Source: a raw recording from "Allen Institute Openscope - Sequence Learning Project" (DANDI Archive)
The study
Head-fixed mice on a running wheel passively watch three 2 s greyscale natural movie clips (A, B, C) while multi-plane two-photon imaging records four visual cortical areas at two depths each. Random-order sessions come before and after training on the repeated sequence A-B-C. The project asks whether cortical neurons come to predict a learned sequence, and whether this is common to several areas.

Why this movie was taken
One recording of many, not chosen for its content; a random-order session with no earlier A-B-C training on record. Awake female mouse 688426, 141 days old, Cux2-CreERT2;Camk2a-tTA;Ai93: GCaMP6f in upper-layer excitatory neurons, brighter when a cell fires. Posteromedial visual cortex (PM), single plane 267 µm deep, 47 min into the session. Left: fluorescence. Right: same field as dF/F against each pixel's median in this clip, 0% black to +45% white; flickering speckle is noise. 142 frames, 0-59.32 s, about 0.42 s apart, each averaging 4 raw frames, so fast events are blurred; motion-corrected, smoothed; 1.2 µm pixels. Stimuli change every 2 s (from 0.8 s); grey screen starts at 14.8, 20.8, 42.8, 46.8 and 48.8 s. Running: about 25 cm/s at 3-6 s, 16 at 6-9 s, otherwise near 0.

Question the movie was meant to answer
Which cells or regions change in fluorescence, when, and is there any relation to clips, grey screen or running?

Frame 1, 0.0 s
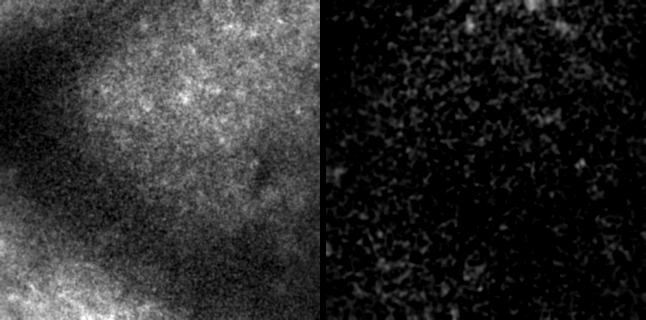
Excitatory neurons in the upper layers of posteromedial cortex (PM), a higher visual area, are being filmed in an awake mouse. Spikes open voltage-gated calcium channels, and GCaMP6f brightens as it binds the incoming calcium, so fluorescence is an indirect, slowed readout of firing. In other work, PM receives much of its visual drive from primary visual cortex, and locomotion and arousal adjust the gain of visual cortical neurons. With no A-B-C training on record and clips in random order, this session can show responses to clips, grey screen or running, and serves as a baseline for later sequence learning.

At this depth the labelled tissue is mostly a diffuse haze, probably neuropil (dendrites and axons) plus out-of-focus cells, with a few brighter, soma-sized spots. The broad dark band crossing it is probably the shadow of a large surface vessel, where absorption by blood hides cells rather than showing they are silent.

The population is largely quiet while the mouse is nearly still and a clip is presumably showing. Most tissue sits near its median, but a few compact patches at one edge and an isolated spot beside the central tissue are raised, perhaps a few cells or processes firing; one frame cannot link them to the clip.

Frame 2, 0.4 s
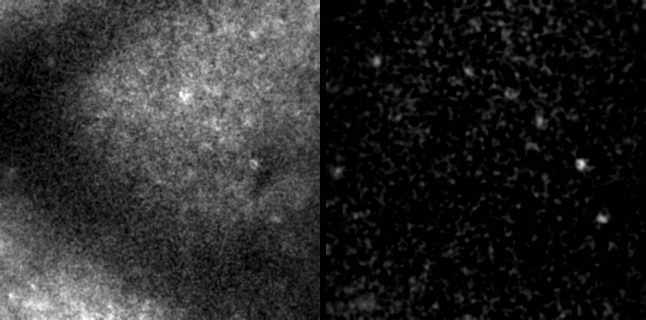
A sparse set of excitatory neurons has become active while the tissue around them stays near its median. The cell beside the small dark gap in the central tissue, already slightly raised, is now the brightest. A second soma-sized spot near the edge of the vessel shadow has newly appeared, and a few fainter ones are scattered between here and the far side of the shadow. Spikes in these cells have probably let in calcium faster than it is cleared, and because GCaMP6f rises within tens to hundreds of milliseconds, the firing is likely only just before or within this interval.

The next stimulus change comes at 0.8 s, so this is not a clip-onset response. The cells may be driven by late features of the current clip or be firing spontaneously; the mouse is nearly still, so running is an unlikely cause. The earlier edge patches have faded, so they were brief activity or a slight shift in focus, which could also explain some of the fainter spots.

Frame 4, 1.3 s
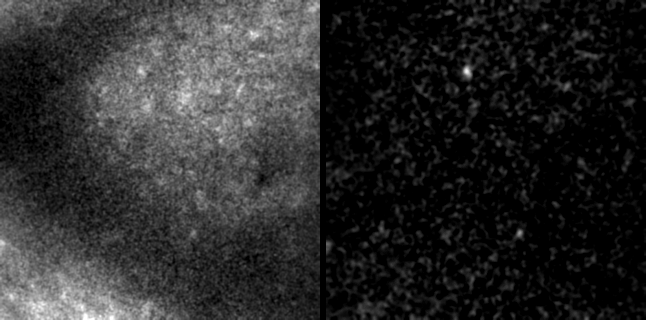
Activity is passing among a few PM excitatory neurons, with no shared population response as the stimulus changes at 0.8 s. The cell beside the dark gap dims over two steps and the one near the shadow's edge drops out at once. Meanwhile another neuron inside the shadow's margin and one in the tissue beyond it flare around 0.8 s. By 1.3 s the first has mostly decayed and the second is back near its median. Such quick losses fit short spike bursts, after which pumps and buffers clear calcium and GCaMP6f releases it within a few hundred milliseconds.

One neuron in the central tissue instead climbs steadily to become the brightest, probably through repeated firing. It was faintly raised at 0.4 s, so at least that early spot was probably a real cell rather than a focus shift, and its rise began before the change. The 0.8 s flares fall too close to the change, given the averaging, to call onset responses; repeats would be needed.

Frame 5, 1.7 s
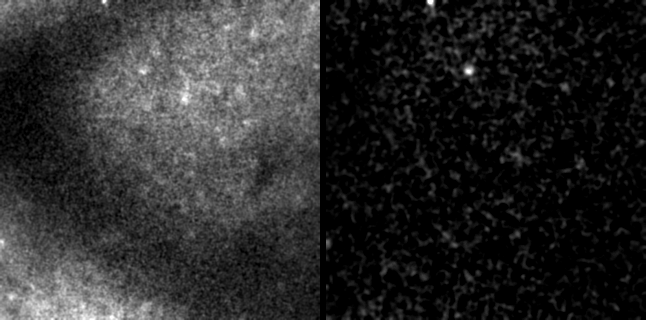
The central neuron that had been climbing now holds its high level, so it is probably still firing. In other work GCaMP6f loses much of its signal within a few hundred milliseconds after a short burst, so a spot this bright across another 0.4 s step needs fresh calcium entry. Its rise began before the 0.8 s change, so the new clip may be prolonging its activity but did not start it.

A second source, cut off by the border of the field on the vessel shadow's far flank, goes from near its median to very bright in one step. It also stands out in the raw fluorescence, and nearby tissue does not brighten with it. The rest of the field stays in register to within about half a micrometre, so a strong burst in a neuron is likely and a shift bringing a bright cell into view is not.

The neuron in the shadow's margin has finished decaying. The rest of the population stays quiet about 0.9 s into the stimulus and before the running bout, so activity remains sparse and cell-specific.

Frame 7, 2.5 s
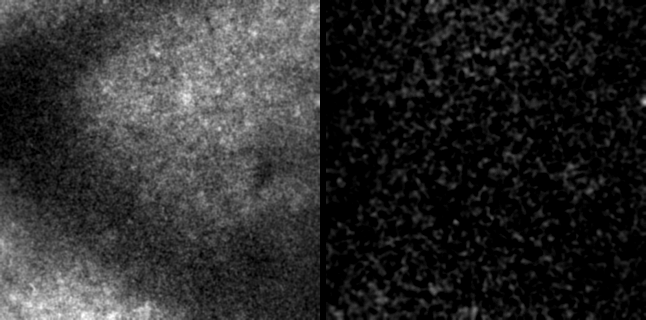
The central neuron has stopped its sustained firing: its GCaMP6f signal falls to a weak remnant at 2.1 s and reaches the tissue level by 2.5 s. Without fresh spikes, calcium is pumped out and buffered while the indicator releases it, which fits a loss over about two steps. The stimulus is due to change only at 2.8 s, so the end of firing is not a response to that change. The cell may have preferred an earlier part of the clip or ended a spontaneous bout.

The source at the border by the vessel shadow stays bright at 2.1 s, then almost disappears in one step, while another source brightens at a different border of the field. The tissue between them does not shift, so both are probably cells cut off by the edge: one ending a burst as calcium is cleared, the other starting. Most interior tissue stays near its median, so just before the running bout no population-wide activation is visible.

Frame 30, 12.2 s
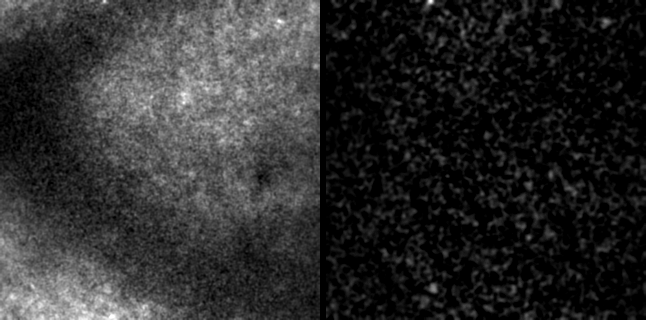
A few PM excitatory neurons fire in turn during the run, without a population-wide rise. Almost nothing is active until about 4.2 s, although speed averages about 25 cm/s at 3–6 s. At 5.0–5.5 s a central neuron and cells on both far sides of the vessel shadow flare together, and others join at 5.9–6.3 s. Clip C starts at 4.8 s, so running and the new clip cannot be separated. Over the whole run about as many cells are active at once as at rest; in other work, faster running often goes with lower activity in PM while a stimulus is shown [PMC8967903].

A cell where the central tissue meets the shadow starts at 8.4 s, late in the slower running, and peaks at 8.8 s. It is bright until 9.7 s and leaves a haze until about 11.4 s. It started before the 8.8 s change, and so slow a fall suggests that some spikes continued. A cell on the shadow's other flank is barely above noise at 10.5 s and clear at 10.9–11.4 s, so its relation to the 10.8 s change is uncertain. The border cell from 1.7 s fires again at 11.4–12.2 s, and a neuron beyond the shadow peaks with it at 11.8 s. By 12.2 s most tissue is near its median again.

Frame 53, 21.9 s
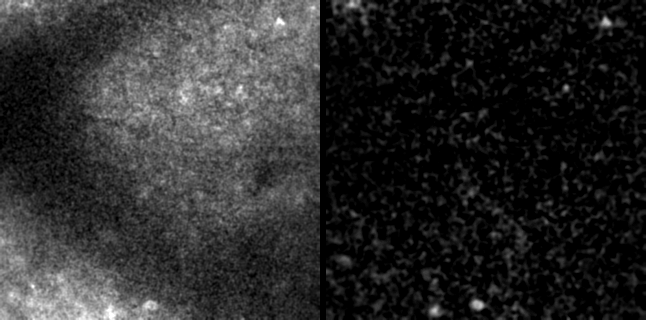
A larger group of PM excitatory neurons than in the earlier frames fires in a staggered burst spanning the end of clip B and the switch to grey screen at 20.8 s, yet most tissue stays near its median. One central neuron is faintly raised at 19.8 s, bright at 20.2 s and peaks at 20.6 s, so the grey screen did not start its firing. Its close neighbour begins rising at 20.6 s, peaks at 21.0 s as the first decays, and is only a remnant by 21.9 s. A cell inside the vessel shadow follows similar timing, which shows that cells there can be active. By 21.9 s activity has shifted mainly to cells near the field's borders.

Smaller groups fired earlier. At 13.5 s, after clip C began at 12.8 s, a neuron beyond the shadow is very bright and two central spots are weaker. A cell in the shadow is active from 16.4 s, during grey, and two central neurons about 40 µm apart follow at 16.8 and 17.2 s as clip C begins, the first staying bright to 17.7 s.

The cells may prefer particular clip features, with some perhaps responding to clip offset, or they may share spontaneous or arousal-related bouts; running is near zero. One clip-to-grey transition cannot separate these. The resting tissue pattern does not change, so a focus shift is an unlikely cause.

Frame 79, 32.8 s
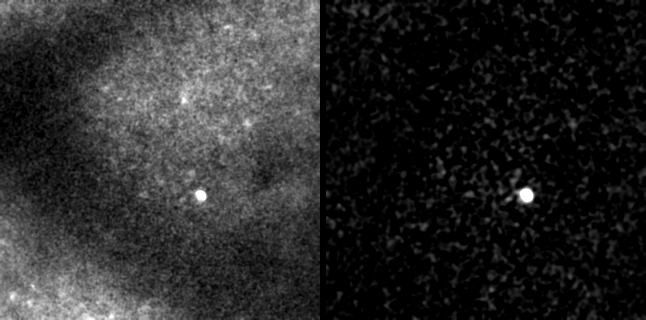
Two PM excitatory cells fire hard in turn while most of the population stays quiet. First, two touching spots at the margin between central tissue and vessel shadow light up at 23.1–23.6 s, again at 25.2–26.1 s and again at 26.9–28.2 s, falling to a remnant between bouts. They rise and fall together about 10 µm apart, so they are probably parts of one cell. The drop at 26.5 s, to about a third in one step, fits calcium clearance during a short pause, since the resting tissue looks unchanged. Bouts begin about 0.3–0.4 s after clip B starts at 22.8 and 24.8 s, but the cell was silent in the earlier B presentations.

Later a central neuron near the shadow, faintly raised at times since 27.3 s, reaches the top of the dF/F scale in one step at 32.4 s. It is just as bright in raw fluorescence and stays in place, so sparse spikes probably gave way to a high-rate burst. At 32.8 s it remains bright, through continued firing or slow clearance of a large calcium load; the saturated scale cannot separate these or rank it against the margin cell. The jump comes about 1.6 s into clip C and before the 32.8 s change, with running near zero, so neither onset nor locomotion drove it. A late clip feature or spontaneous bursting could.

Other cells flare briefly, including a pair beyond the shadow at 23.6 s.

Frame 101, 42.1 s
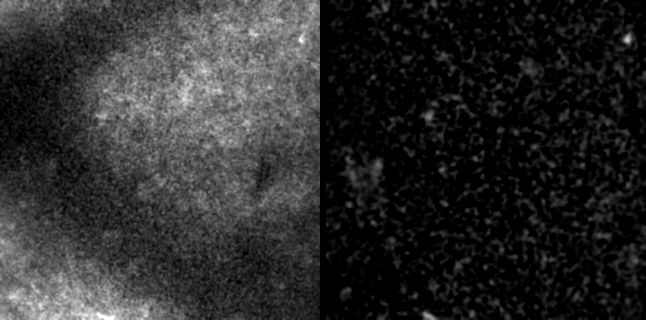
Two strongly active PM neurons overlap and then hand over while most of the population stays near its median. The central cell that burst at 32.4 s fades until 34.5 s, rises again from 34.9 s and stays near the top of the scale from about 35.3 to 38.3 s. It then declines, so its weak signal at 39.5–40.4 s is the tail of this second bout, stretched by slow clearance or a few last spikes. A plateau of about 3 s needs sustained spiking.

The second rise belongs to a group of about six cells that brighten at 34.9–35.3 s, within about half a second of clip C starting at 34.8 s. They include a central neighbour, a border cell and cells beyond the shadow. This looks like shared onset drive, but a chance or arousal-related event is possible; running is near zero.

The margin cell, seen as two touching spots, is weakly raised from 34.9 s, bright at 37.9–38.3 s and nearly dark by 39.1 s. It goes from a faint haze at 39.5 s to bright at 40.0 s, holds near the top of the scale at 40.4–41.2 s, then falls to a trace by 42.1 s. This last bout starts before clip B at 40.8 s, outlasts that change, and ends before grey at 42.8 s, so neither change explains it. The late haze inside the shadow could be out-of-focus activity.

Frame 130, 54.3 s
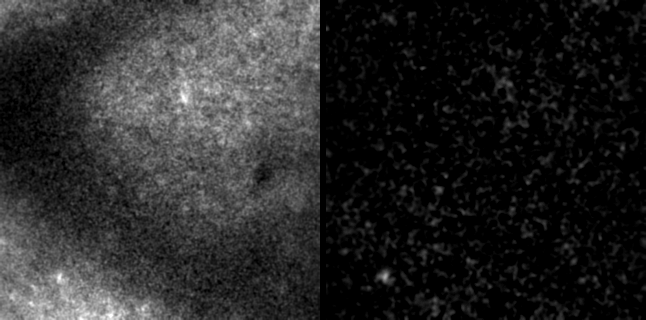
PM neurons stay sparsely active through two grey periods and into new clips. The border cell at the shadow's far flank fires at 43.3–44.2 s, about 0.5 s after grey begins, and then little is active until 46.3 s. From 47.1 s a neuron inside the vessel shadow fires until about 49.2 s, across both grey presentations that start at 46.8 and 48.8 s, joined at first by the border cell and a cell beyond the shadow. PM cells are therefore not silenced by a blank screen. The shadow neuron did not fire in earlier grey periods, so a general grey response is unlikely. Two central neurons then brighten at 50.1–50.9 s; one is clearly rising before clip A starts at 50.8 s.

At 53.4 s, about 0.6 s after clip C starts at 52.8 s, two spots beyond the shadow and one on its opposite flank become bright in one step. The flank source is gone by 53.9 s; the pair dims in place, and by 54.3 s only one remains, weakly raised. This fits a brief burst followed by calcium clearance. The shared step is a candidate onset response, but the same two cells beyond the shadow also fired together at 23.6 s, during clip B, so they are not selective for C. They may share input or an arousal-related event; running is near zero.

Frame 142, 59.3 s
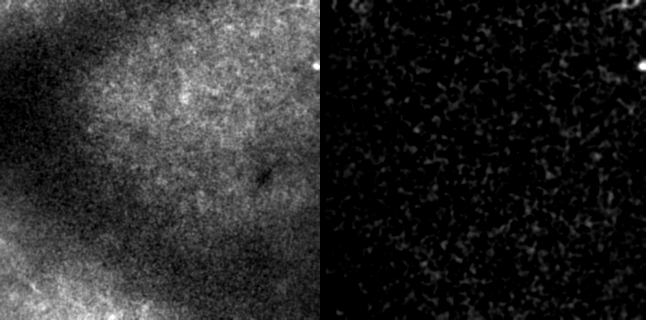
One cell at the border of the central tissue is very bright from 56.4 to 59.3 s while most of the PM population is quiet. A single burst would have faded from GCaMP6f by then, so spikes must keep bringing in calcium. The signal falls at 57.2 s, recovers from 57.6 s to the top of the scale by 58.1 s, and is slightly lower by 59.3 s, which fits repeated bursts. The rest of the field does not shift and the same spot was active at 34.9–37.0 s, so this is probably a real cell cut off by the edge rather than movement. It is bright before the switch to clip A at 56.8 s, so that change did not start it.

A source in the corner beyond the shadow is bright at 55.5–55.9 s. A neuron on the shadow's flank flares at 58.5 s and is fading by 58.9 s, and a weaker central spot at 58.1–58.5 s is gone by 58.9 s. All probably fired briefly, with running near zero.

The 53.4 s group, which fired after clip C began, does not fire together again after C repeats at 54.8 s, nor after clip A at 56.8 or 58.8 s. This argues against a reliable onset response to clip C as well as against a general one.

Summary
In upper-layer PM, visual input and brain state drive excitatory neurons to spike. Calcium enters, and GCaMP6f reports it with a delay. Throughout, a few neurons fired in turn, usually about two at once and at most about eleven, while most tissue stayed near its median.

Brief bursts came at 0.4–2.1 s. During the run several cells fired at 5.0–6.7 s, and a cell near the shadow fired from 8.4 s. A staggered group fired around 20.6 s, with close neighbours peaking at 20.6 and 21.0 s.

Two cells fired longest. The margin cell (two touching spots) was active intermittently at 23–28 s and again, weakly then strongly, at 35–42 s. A central cell fired from 32.4 s, faded by 34.5 s, and fired again from 34.9 s until its signal faded near 40 s. About six cells brightened together at 34.9–35.3 s. A neuron in the shadow fired at 47–49 s under grey screen, a small group at 53.4 s, and a border cell from 56.4 s. The field stayed in register to about half a micrometre, so border sources are probably cells.

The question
Partly answered. The movie shows which spots changed and when, but rarely why. The resting tissue showed no shared step at stimulus changes (average under about 0.2%). The groups at 34.9 and 53.4 s, soon after clip C began, are the best onset candidates, but the 53.4 s group did not fire together after C at 54.8 s, and two of its cells had fired together during clip B. Overall, activity patterns were only slightly more alike for repeats of one stimulus than for different ones (correlation difference about 0.04, weak evidence), against about 0.34 in a shallower PM recording from another mouse. Firing at 20.2 s preceded the grey screen, and cells fired during grey at 43 and 47–49 s, without a response common to all grey periods. About as many cells were active while running as at rest, but one short run is weak evidence.

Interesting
First, the margin cell's bouts cluster into two epochs. Some began soon after clip B at 22.8 and 24.8 s, yet the cell was silent in the B presentations before 20 s and at 32.8 s. Clip tuning alone therefore does not explain it; slow excitability or arousal might. Confidence in the clustering is high, in the cause low. Many repeats aligned to pupil size would test it.

Second, the strong central cell was almost silent through the first three C clips (4.8, 12.8 and 16.8 s), then burst late in C at 32.4 s and again just after C began at 34.8 s. Its long plateau could be a persistent state of the cell or gain from the recent repeats of C (low confidence). More C presentations would decide.

Third, the border cell first seen at 1.7 s fired in seven bouts, each starting within about 1 s of a stimulus change, though under B, A and grey and not after every change. It may respond to change itself, but it was picked out afterwards (low confidence). The rest of the session could test this.

